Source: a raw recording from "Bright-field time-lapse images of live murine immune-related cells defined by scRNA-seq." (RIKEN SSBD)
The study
The depositors filmed single live mouse cells without labels, then isolated each with an automated cell picker and assigned its type by single-cell RNA sequencing. One set covers three cell lines (T cell, leukemia, hematopoietic progenitor); the other covers primary blood CD4+ T, CD8+ T and B cells.

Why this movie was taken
It is one of many recordings linking a cell's appearance to its sequenced type, and was not chosen for any event. This cell was typed as the leukemia line; the lines were apparently imaged as a mixture (inferred from the file name). Greyscale transmitted light, Nikon Ti2-E, 20x objective, one focal plane; brightness is optical contrast and depends on focus, not a reporter. 30 frames, 1 min apart, 0 to 29 min. The field is 32 x 32 µm, enlarged 4x to 0.08 µm per pixel, with fixed contrast and no frames dropped or averaged. The crop appears re-centred on the cell (inferred), so travel cannot be measured and neighbours or debris may shift. Any other cell in view is of unknown type. No treatment or control is recorded; medium, temperature and substrate are unknown.

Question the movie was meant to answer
What do the shape, outline and internal texture of this cell look like over 29 minutes, and do they change?

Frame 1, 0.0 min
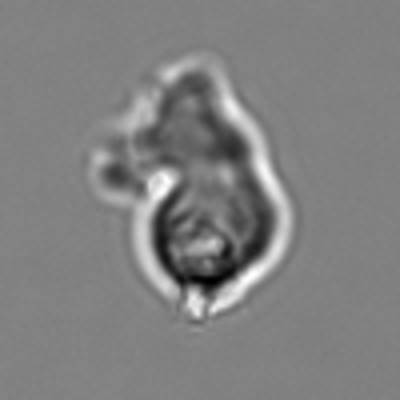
This leukemia-line cell is polarised, with a thick rounded body at one end and a thinner, irregular extension at the other. It is about 20 µm long and 12 µm across the body, so it is far from the sphere expected of a resting suspension blood cell. In motile leukocytes generally, actin polymerisation pushes out the front while cortical myosin II squeezes the body and rear, and the nucleus and organelles are carried along between them.

The tapered extension looks smooth and low in contrast, as thin, organelle-poor cytoplasm would. A small side lobe projects from its flank beside a deep notch, and is probably a second protrusion or a bleb, although an attached fragment or neighbour is possible. The body holds coarse texture, probably vesicles and other organelles crowded near its pole, and a small refractile nub there could be a uropod-like tail or a retraction remnant. Without a label, the nucleus cannot be placed confidently.

The shape suggests amoeboid crawling, but one frame cannot show direction, and the re-centred crop hides travel. The unbroken outline argues against gross lysis. The recording tests whether this asymmetry persists, turns over or collapses in 29 minutes, without any perturbation to explain why.

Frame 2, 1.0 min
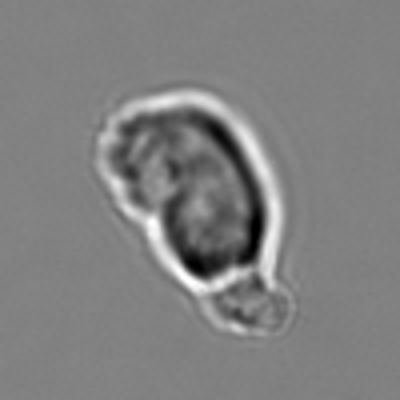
The leukemia cell has rebuilt its outline within a minute, so the polarity seen at the start was not a fixed shape. The smooth tapered extension and the separate flank lobe are no longer distinct. That end is now a broad, blunt lobe with streaky internal texture, perhaps because the cell drew both protrusions back and merged them. The flank lobe's loss as a separate body fits a protrusion better than a neighbour, though a detached fragment is not excluded.

At the opposite pole, near the earlier nub, a thin lobe about 6 µm wide now projects beyond the sharply bounded thick body. Actin polymerisation could have spread it as a flat sheet, or myosin-driven pressure could have inflated a bleb; its mottled interior does not decide between them. The nub may therefore have been an early protrusion rather than a uropod-like tail. Rolling or turning of the whole cell could produce the same apparent switch, so reversed migration is not shown.

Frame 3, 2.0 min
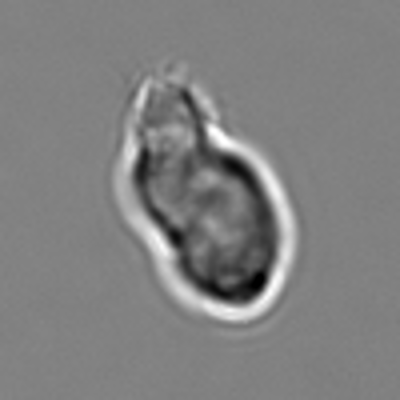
The leukemia cell has swapped its protrusions again: the thin lobe seen a minute ago is gone, and the opposite end has grown out. The pole that carried the lobe is now smooth, rounded and thick. Either myosin-driven contraction of the cortex withdrew the lobe, or the body's cytoplasm flowed into it and filled it; the re-centred crop cannot separate these. A lifetime of under two minutes would suit a bleb or a short-lived actin sheet.

The blunt, streaky lobe at the other end has narrowed into an extension about 5 µm wide, tipped by a faint, frayed fringe. That fringe is probably thin ruffling membrane driven by actin, although retraction fibres could look similar. A shallow indentation persists on one flank, and the thick body keeps its mottled interior, so the bulk of the cell seems steadier than its ends. This resembles the starting polarity, weakening the case for a lasting reversal, though rolling remains possible.

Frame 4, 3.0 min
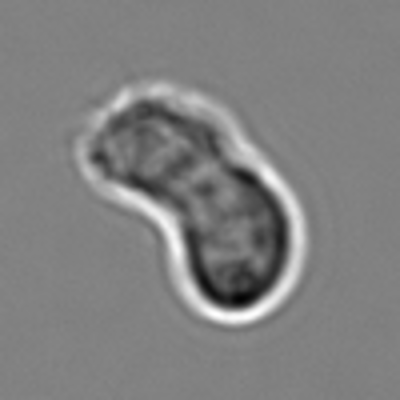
The leukemia cell is pushing cytoplasm into the end that carried the frayed fringe, which now looks more like a leading edge. The narrow extension has widened into a broad lobe about 7 µm across, filled with mottled cytoplasm and bent to one side. Its uneven, scalloped margin suits actin-driven ruffling better than a smooth pressure-driven bleb.

The thick body has slimmed from about 10 to 8 µm while the lobe filled, so contents probably flowed forward, perhaps squeezed by cortical myosin; this corrects my view that the bulk was steadier than the ends. The shallow flank indentation has deepened into a smooth bend, and the notch on the other flank has largely filled out. Asymmetric protrusion could steer the front this way, though rolling could also change both widths.

The opposite pole stays rounded and smooth, with grainy material still near it, as in a contractile rear. Growth at the same end for two minutes favours renewed polarity, but travel remains unmeasured.

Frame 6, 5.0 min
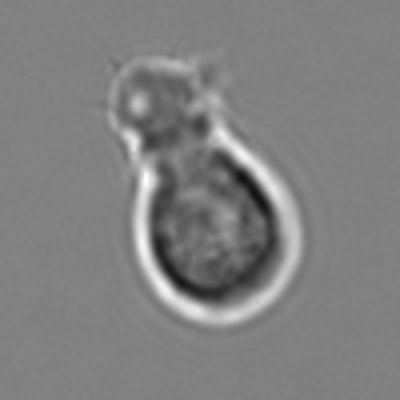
The leukemia cell has shifted its bulk back into the body, leaving the lobe at the frayed end smaller and thinner. By 4 min that lobe had crumpled into frilly folds and small projections, and a flank bend had sharpened into a deep notch. By 5 min it was a pale, rounded knob about 7 µm wide, while the body had broadened from about 8 to 10 µm inside its rim. Cortical myosin probably squeezed cytoplasm out of the lobe, though rolling could contribute.

This weakens my reading of the lobe as a leading edge: it may be a failed front, or a uropod-like rear. Fine hairs around the knob could be filopodia or retraction fibres left on the substrate. The bright spot inside may be a vacuole, perhaps fluid engulfed by the ruffles, or a membrane bump out of focus.

At the opposite pole, a smooth, organelle-poor crescent now lies beneath the outline on one side. It could be a new bleb or broad protrusion, but direction of travel remains unresolved.

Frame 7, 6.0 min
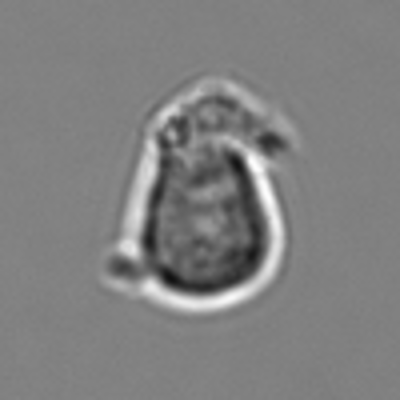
The leukemia cell has remodelled both ends within a minute while shortening from about 21 to 19 µm. The rounded knob has collapsed into a low, peaked cap about 12 µm across, one side of which overhangs the flank as a flap. Actin probably spread the membrane sideways as the cortex pulled the knob back; the fine hairs are no longer visible, so they may have been retracted. This sideways spread suits a ruffling front better than a compact uropod, but does not establish direction.

A ring-shaped body sits in the cap on the side where the bright spot was, which modestly favours a vacuole if the two are the same structure.

Near the opposite pole, the pale crescent has gone, so it was transient or a focus effect. A bud about 3 µm wide now projects from the other flank. It is probably a bleb or small protrusion, although adhering debris is possible. The body stays grainy and sharply bounded, so remodelling remains concentrated at the ends.

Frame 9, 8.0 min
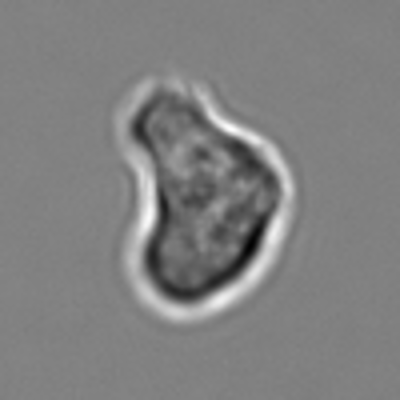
The leukemia cell has turned its sideways flap into part of the body, which favours a real protrusion that cytoplasm can enter. By 7 min the flap had swollen into a mottled lobe with a notch beneath it; by 8 min the notch had smoothed out and the lobe had become a broad shoulder. Actin probably spread the membrane first, then cortical contraction elsewhere pushed contents in, though rolling could expose the same bulge.

The opposite flank creased at 7 min and is now concave, so remodelling is no longer confined to the ends, as I said at 6 min. An extension about 5 µm wide with a frayed tip again stands at the ruffling end, while the far pole stays smooth and rounded. That recurring arrangement suggests an underlying polarity, but not travel.

The flank bud was gone by 7 min, as expected of a retracting bleb, although detached debris remains possible. The ring-shaped body is no longer distinct, so its identity as a vacuole stays unproven.

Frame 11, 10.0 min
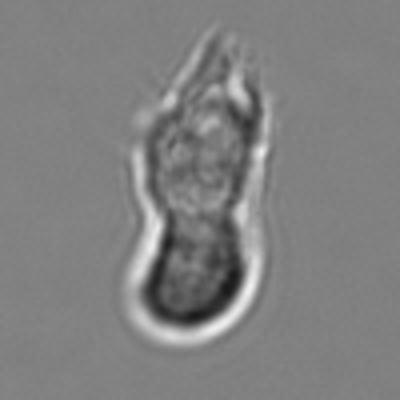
The leukemia cell first gathered itself into a compact oval, then stretched from about 19 to 25 µm in one minute. By 9 min the concave flank and opposite shoulder had smoothed away, and folded membrane crowned a pale cap at the ruffling end. By 10 min that cap had become a vesicle-rich lobe about 8 µm wide, bearing pointed, thin sheets separated by a cleft. Actin probably drove the sheets out while the cortex squeezed cytoplasm in behind them.

A waist about 5.5 µm wide now separates this lobe from the thick, smooth opposite pole. Myosin may be tightening the cortex there; in other crawling leukocytes Rho-ROCK-myosin contractility acts mainly on the rear (PMC9869768), and nothing here reports it directly. Stretching alone could also thin the cell. Cytokinesis is less likely, since no mitotic rounding was seen.

This strengthens the case for the ruffled end as the front, but sheets left stuck during retraction could also look pointed. The pale strip bridging the waist on one flank may be a membrane veil or a focus effect.

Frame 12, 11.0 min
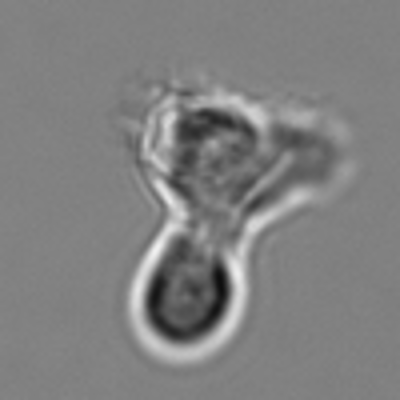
The leukemia cell has redirected its front sideways: the pointed sheets have gone, and a new lobe about 5 µm wide leans out from one flank, making that end about 16 µm across. The cell has shortened from about 25 to 21 µm along its axis, so it probably folded the forward sheets back while actin spread membrane laterally. Stacked folds and fine hairs on the other flank fit ruffles sweeping rearward. The lobe's outline runs smoothly into the waist, so a neighbour is less likely. It grew from the flank that carried the pale strip, which favours my veil reading. Its blurred tip may be lifted out of focus, and the straight line at its base is probably a fold or cleft.

The waist has tightened from about 5.5 to 4.5 µm, while the smooth pole has slimmed from about 8 to 7 µm into a pear shape. Myosin there may be squeezing contents through the grainy neck, as expected of a contractile rear, although rolling could also change these widths. Competing protrusions suggest an unsettled steering direction within a stable polarity.

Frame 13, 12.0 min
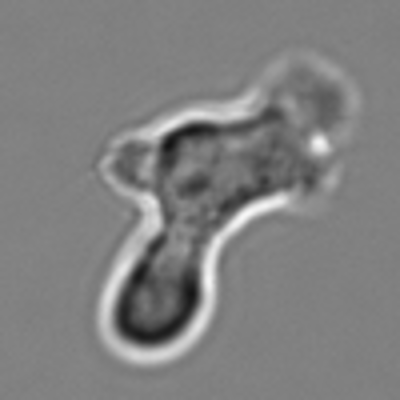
The leukemia cell has committed, at least for now, to the sideways lobe and is stretching toward it. That lobe, pale and blurred a minute ago, is now filled with mottled cytoplasm, and beyond it a new smooth, rounded, organelle-poor lobe about 7 µm across has spread. Actin probably built this thin sheet while contraction behind pushed contents into the older protrusion; its smooth arc could also be a bleb, but its faint rim suggests thin cytoplasm. The cell now spans about 27 µm.

The former crown of folds has flattened into a sharp, smooth edge, and the other flank keeps only a small pocket, probably a losing protrusion. This looks like competition resolved by turning, settling some of the indecision noted at 11 min.

The waist stays about 4 µm wide but has lengthened into a neck, while the smooth bulb stays similar in width. Stretching between the rear and the advancing front could draw it out, with or without further contraction. The bright spot beside the new lobe may be a vacuole or a membrane fold.

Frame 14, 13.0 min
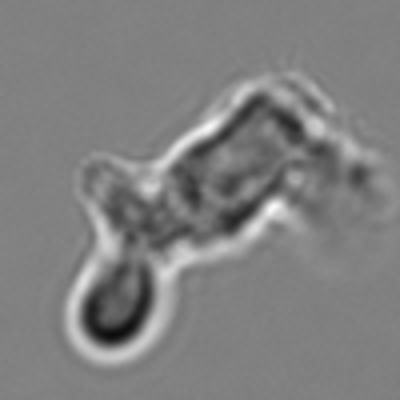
The leukemia cell is probably transferring bulk forward from the rear bulb while it keeps turning. The smooth bulb has shrunk from about 6.5 to 5.5 µm wide, and its neck has shortened and narrowed to roughly 3 µm. Beyond the neck, a thick, sharply bounded block of cytoplasm has formed where the cell was mottled and flatter. Myosin-driven squeezing of the rear probably moved contents through the neck, although rolling or a change in cell height could also thicken the block.

The smooth front lobe has gone, leaving parallel folds that fit ruffles collapsing backward. Beside them, a faint, ragged-edged fan has spread still further round on the flank toward which the cell has been turning, probably a new actin-driven sheet. The axis from bulb to front has swung about 40° in one sense since 10 min. The lobe at 12 min was therefore brief, but the turn it belonged to has continued.

The flank pocket that I called a losing protrusion has instead lengthened and filled with mottled cytoplasm. It now sits near the neck, perhaps held by adhesion as the body stretched past it, or still competing as a second front.

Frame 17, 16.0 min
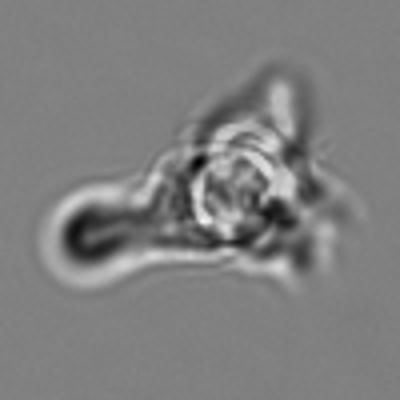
The leukemia cell is cycling its front through spreading, filling and folding while its rear persists as a narrow tail and the whole axis keeps turning. By 14 min two thin, organelle-poor veils flanked a rounded body, the larger about 11 µm wide, probably actin sheets. By 15 min mottled cytoplasm had spread into two broad lobes separated by crumpled ruffles, repeating the sheet-first, filling-second order seen earlier. By 16 min the lobes had drawn in around a ring about 6 to 7 µm across with stacked arcs beside it. This could be a circular dorsal ruffle or macropinocytic cup, but a vacuole, or the nucleus beneath a dome, could look similar. A blurred, pointed protrusion beyond it has probably lifted off the substrate.

The flank pocket merged into the rear by 14 min, so it was not a lasting second front. The smooth tail stays about 4 to 5 µm wide. Tail and front have swung together by about 30° since 13 min, in the same sense as before, so the cell is turning as a unit rather than wagging its tail. Polarised neutrophils often steer their front through a U-turn instead of building a new one (PMC8595366), and this may be similar, although pivoting about an adhesion would also fit.

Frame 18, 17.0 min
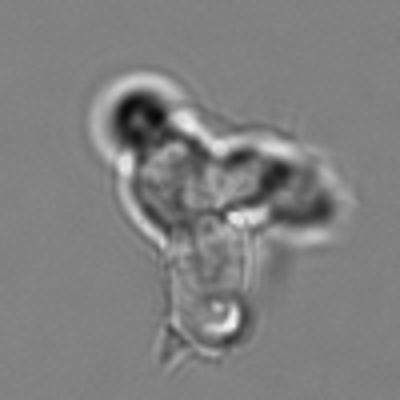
The leukemia cell has swung about 70° within a minute, split its front into two arms and drawn its tail in. The turn keeps the earlier sense but is far faster than the roughly 10° per minute since 10 min, so the cell may have pivoted on an adhesion or rolled rather than steered. The arms lie at angles to the tail roughly like those of the protrusions at 16 min, and may be the same ones carried round.

One arm is a thin, sharply focused sheet about 7 µm wide and 10 µm long, filled with fine granular cytoplasm. Actin probably spread it along the substrate. The other arm is a thicker, blurred lobe, perhaps lifted off the surface, and it may compete with the sheet for cytoplasm.

The long tail has shortened to a round knob about 5 µm across, set directly on the thick body. Myosin-driven squeezing could have emptied it into the body and arms, although tilting could foreshorten it.

The large ring has gone, which favours a transient ruffle or cup over the nucleus or a lasting vacuole. A bright-edged round body about 3 µm across now sits near the sheet's tip; it may be a macropinosome or a folded ruffle, but no link to the ring is shown. Forked threads at the sheet's corner are probably filopodia or retraction fibres.

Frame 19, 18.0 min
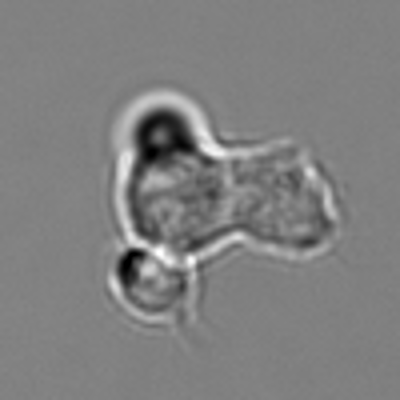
The leukemia cell has resolved its forked front in favour of the arm that was thick and blurred. That arm is now a flat, finely granular lobe about 8 µm wide, sharply focused and continuous with the body, so it has probably settled onto the substrate while cytoplasm spread through it. A whole-cell tilt could also have brought it into focus.

The thin sheet has lost the competition, collapsing within a minute from about 10 µm long to a rounded knob about 6 µm across, pinched where it meets the body. Cortical contraction probably gathered its membrane and pushed contents back, although a bleb could look similar. The fine threads beside the knob fit retraction fibres better than exploring filopodia. The bright-edged round body is no longer distinct, so its identity as a macropinosome remains unproven.

The smooth tail knob remains about 5 µm wide, but its join with the body has opened on one side, suggesting a relaxing neck or continued merging. The rear thus outlasts another front.

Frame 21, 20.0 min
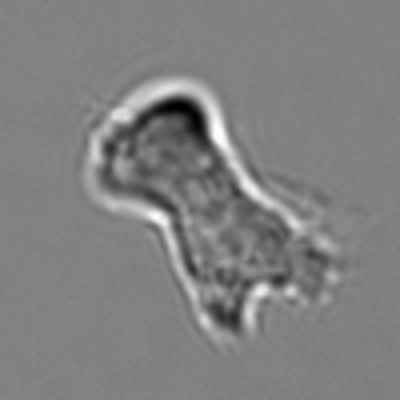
The leukemia cell has consolidated into one axis: it absorbed its losing protrusion and then its tail knob, while the winning lobe advanced and split again. By 19 min the pinched knob had shrunk to a tuft trailing fine threads, which supports retraction fibres. The winning lobe had thickened, and beyond it a thin, scalloped extension about 6 µm wide had grown, again sheet first and filling second.

By 20 min the tail knob had merged into a smooth, broad rear about 9 to 10 µm wide, so its open join at 18 min was probably merging. Cortical relaxation could have let cytoplasm flow back into it, although rolling could also hide the knob. A crumpled rear margin with faint hairs may mark the collapsed knob.

The front now bears a tapered prong and a frayed, beaded sheet, separated by a concave edge. Actin probably drives both, with tension drawing the edge between them inward. Hairs along the flank behind the sheet fit membrane left by retraction.

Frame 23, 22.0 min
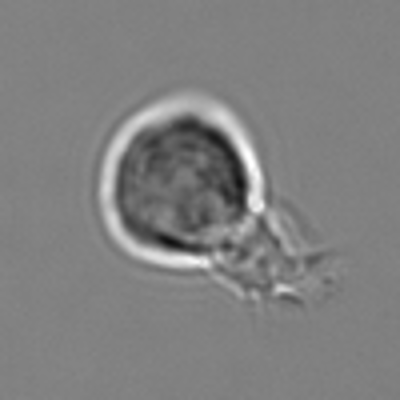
The leukemia cell has pulled most of its contents out of the split front and rounded up, in two steps. By 21 min it had shortened from about 23 to 20 µm: the tapered prong had shrunk to a small lobe, while the frayed sheet had filled into a smooth-edged one, again sheet first and filling second. By 22 min both lobes had gone and the body had swollen from about 8 to 10.5 µm inside its rim, leaving one tapered, pleated extension. Cortical myosin probably drove cytoplasm back as adhesions released, although the cell may also have tipped upright, since the far rim is now blurred.

The single axis I described at 20 min was therefore brief. The extension's thin veils and threads could be an anchored remnant or a front restarting. Its survival, and the speed of rounding, argue against mitotic rounding, and the unbroken rim argues against lysis. A bright arc about 4 µm long inside the body at 21 min vanished within a minute, so it was probably a passing fold or ruffle rather than a lasting vacuole.

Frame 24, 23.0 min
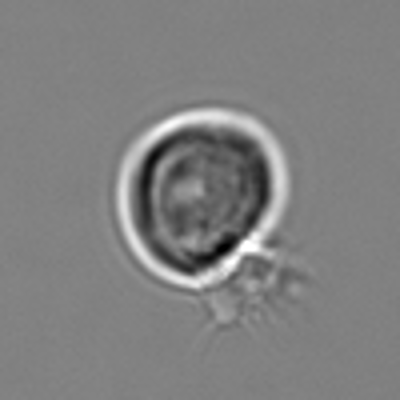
The leukemia cell has nearly finished rounding up by drawing the remaining cytoplasm out of its extension. The body edge, open into the extension a minute ago, is now almost sealed across its base as a straight, sharply bounded side, while the rest of the outline is smooth and rounded. Cortical myosin tension probably drove this as actin protrusion faltered.

Outside that edge lie a thin, crumpled remnant, a pale pad about 2 µm wide and a fan of fine radiating threads. Threads left behind as a margin withdraws fit retraction fibres held by adhesions, so this favours the anchored remnant over the restarting front I offered at 22 min. Filopodia from a new front are not excluded.

Within the body, a rounded contour about 7 to 8 µm across encloses a pale patch. It may be the nucleus, now clearer because the cell is rounder, or an optical effect of a thick sphere. The body stays about 10 to 11 µm wide with an intact rim, so neither swelling nor lysis is evident.

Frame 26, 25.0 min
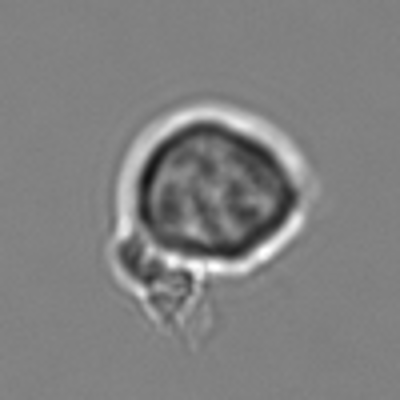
The leukemia cell has interrupted its rounding and begun protruding again from the margin beside its old extension. By 24 min the outline was a compact oval, but a thin frilled membrane had appeared beside the fading fan of threads. By 25 min a mottled, sharply rimmed lobe about 8 to 9 µm long and 4 µm wide occupied that flank, roughly 50° further round the body than the extension at 23 min, in the sense in which the cell had turned earlier. Actin probably rebuilt the sheet, then cytoplasm filled it, as in earlier cycles. Since frill and threads coexisted at 24 min, new growth beside the remnant seems likelier than rotation alone, though the body may also have shifted over threads fixed to the substrate. Rounding was therefore probably a pause rather than mitotic entry.

The smooth outline has become angular, suggesting uneven cortical tension. One corner, away from the lobe, adjoins a faint, blurred projection, perhaps a second, out-of-focus protrusion. The possible nuclear contour has dissolved into blotchy texture, so that identification is weaker. A ring and pale patch near the frill at 24 min were gone a minute later, as passing ruffles would be.

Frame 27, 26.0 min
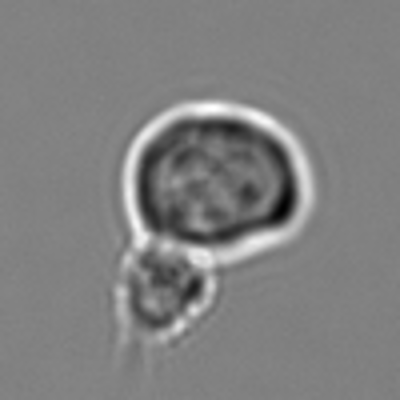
The leukemia cell is filling its new lobe rather than withdrawing it, which supports renewed protrusion after the pause. The lobe has broadened from about 4 to 6 µm inside its rim and become a rounded pouch of coarse, mottled cytoplasm. The body has meanwhile flattened slightly along the axis toward the lobe, from about 11 to 10 µm. Cortical myosin probably squeezed contents through the base, where the body's edge is now less distinct on one side, although a slight roll could change both outlines.

The pouch's beaded margin suits small ruffles or folds better than a smooth bleb. Blurred threads trail from one side of its tip, in a different place from those a minute ago; they could be filopodia or retraction fibres on a swinging lobe.

Most of the body's angles have rounded out, and the faint projection at one corner has gone, so it was not a lasting second front. The flank beside that corner is now slightly concave, suggesting local cortical contraction.

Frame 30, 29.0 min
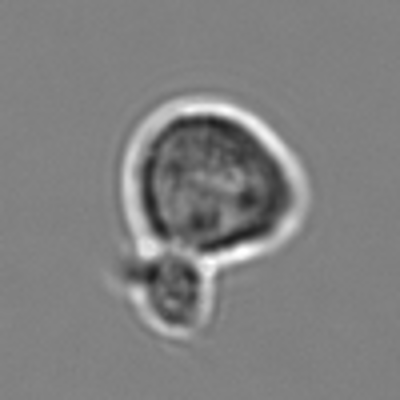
The leukemia cell extended its lobe in a second step, then drew it back, so the filling seen at 26 min did not mature into a lasting front. By 27 min the pouch carried a narrow knob at its tip, making the extension about 8 to 9 µm long. By 28 min it was a streaky stalk with a blurred end, probably lifted off the substrate. By 29 min it was a sharper, smooth-edged knob about 4 µm wide and 6 µm long, with a blurred spur near its base. Cortical tension probably shortened it; the spur may be the old tip folded sideways or a new protrusion.

The body's dark edge has opened at the lobe's base, supporting continuous cytoplasm. The body remains about 11 µm wide, now tapering to a blunt corner. Its two dark spots at 28 and 29 min could be organelles or dense nuclear regions.

Over 29 minutes, then, the cell repeatedly rebuilt its shape, ending compact but still protruding, with an intact rim and no visible division.

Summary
This leukemia-line cell behaved as a restless, polarised cell that kept building and withdrawing protrusions. No single protrusion lasted, but one pole stayed smooth and rounded from about 2 to 21 min, so its polarity was steadier than its fronts. Actin probably spread thin, organelle-poor membrane first, and cortical myosin then squeezed cytoplasm into it, as in other amoeboid leukocytes; neither protein was labelled.

From 0 to 9 min the cell swapped and reshaped lobes within single minutes, while its thick body stayed comparatively coherent. From 10 to 17 min it elongated, reaching about 27 µm at 12 min. A smooth rear bulb stood behind a narrow neck while sheets and lobes competed at the other end. Rear and front turned together through about 165° in one sense between 10 and 21 min, about 70° of it between 16 and 17 min, with small reversals. At 18 min one arm of a forked front collapsed as the other spread, and by 20 min the rear knob had merged into a broad rear. The cell then retracted and nearly rounded up by 23 min, leaving fine threads outside its margin. It protruded again from 24 min, beside the old extension, and ended compact, with one knob still attached. Its rim stayed intact throughout, and no division was seen.

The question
The movie answers the descriptive question clearly, but the causes only partly. The cell's shape and outline changed strongly: an irregular pear (0 min), a blunt body with a flap and bud (6 min), an elongated cell with a necked bulb and ragged fan (13 min), a body with a forked front (20 min), and a rounded body with a knob (29 min). Its texture stayed mottled overall, but rings, folds and pale patches came and went, partly with focus and cell height. The nucleus was never identified confidently. One focal plane cannot exclude rolling, and the re-centred crop hides travel. Three other leukemia-line cells were compared: one stayed nearly spherical, one was spherical and then divided, and one kept a small tail knob opposite frilled membrane but changed less. A hematopoietic-progenitor cell also extended and withdrew lobes. This behaviour is therefore one state of the leukemia line, and in these few cells does not by itself distinguish the type.

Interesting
1. Thin sheets often preceded cytoplasmic filling (6 to 8, 14 to 15 and 24 to 25 min). This could mean actin-led protrusion followed by pressure-driven flow. I am moderately sure of the order, less of the mechanism. Imaging labelled actin, myosin and cytoplasm in 3D, with Arp2/3 or myosin inhibition, would test it.

2. The smooth rear bulb (10 to 16 min) outlasted several fronts while the whole axis turned, then shortened and merged by 20 min. It may be a uropod that keeps the rear in place while the front steers; polarised neutrophils often make U-turns rather than repolarise, and myosin II makes a strong rear refractory to new signals (PMC8595366). I am moderately sure of the persistence and the turn, but unsure of its identity, and the jump at 17 min could be passive pivoting or rolling. Labelled phospho-ERM proteins and myosin, with uncropped tracking, would show whether it trails.

3. Ring-like structures (6, 16 and 24 min) appeared beside folded membrane and soon became indistinct. They could be macropinocytic cups or circular ruffles, but focus effects remain plausible, so my confidence is low. Fluorescent dextran uptake with a membrane label and faster z-stacks would test for engulfment.

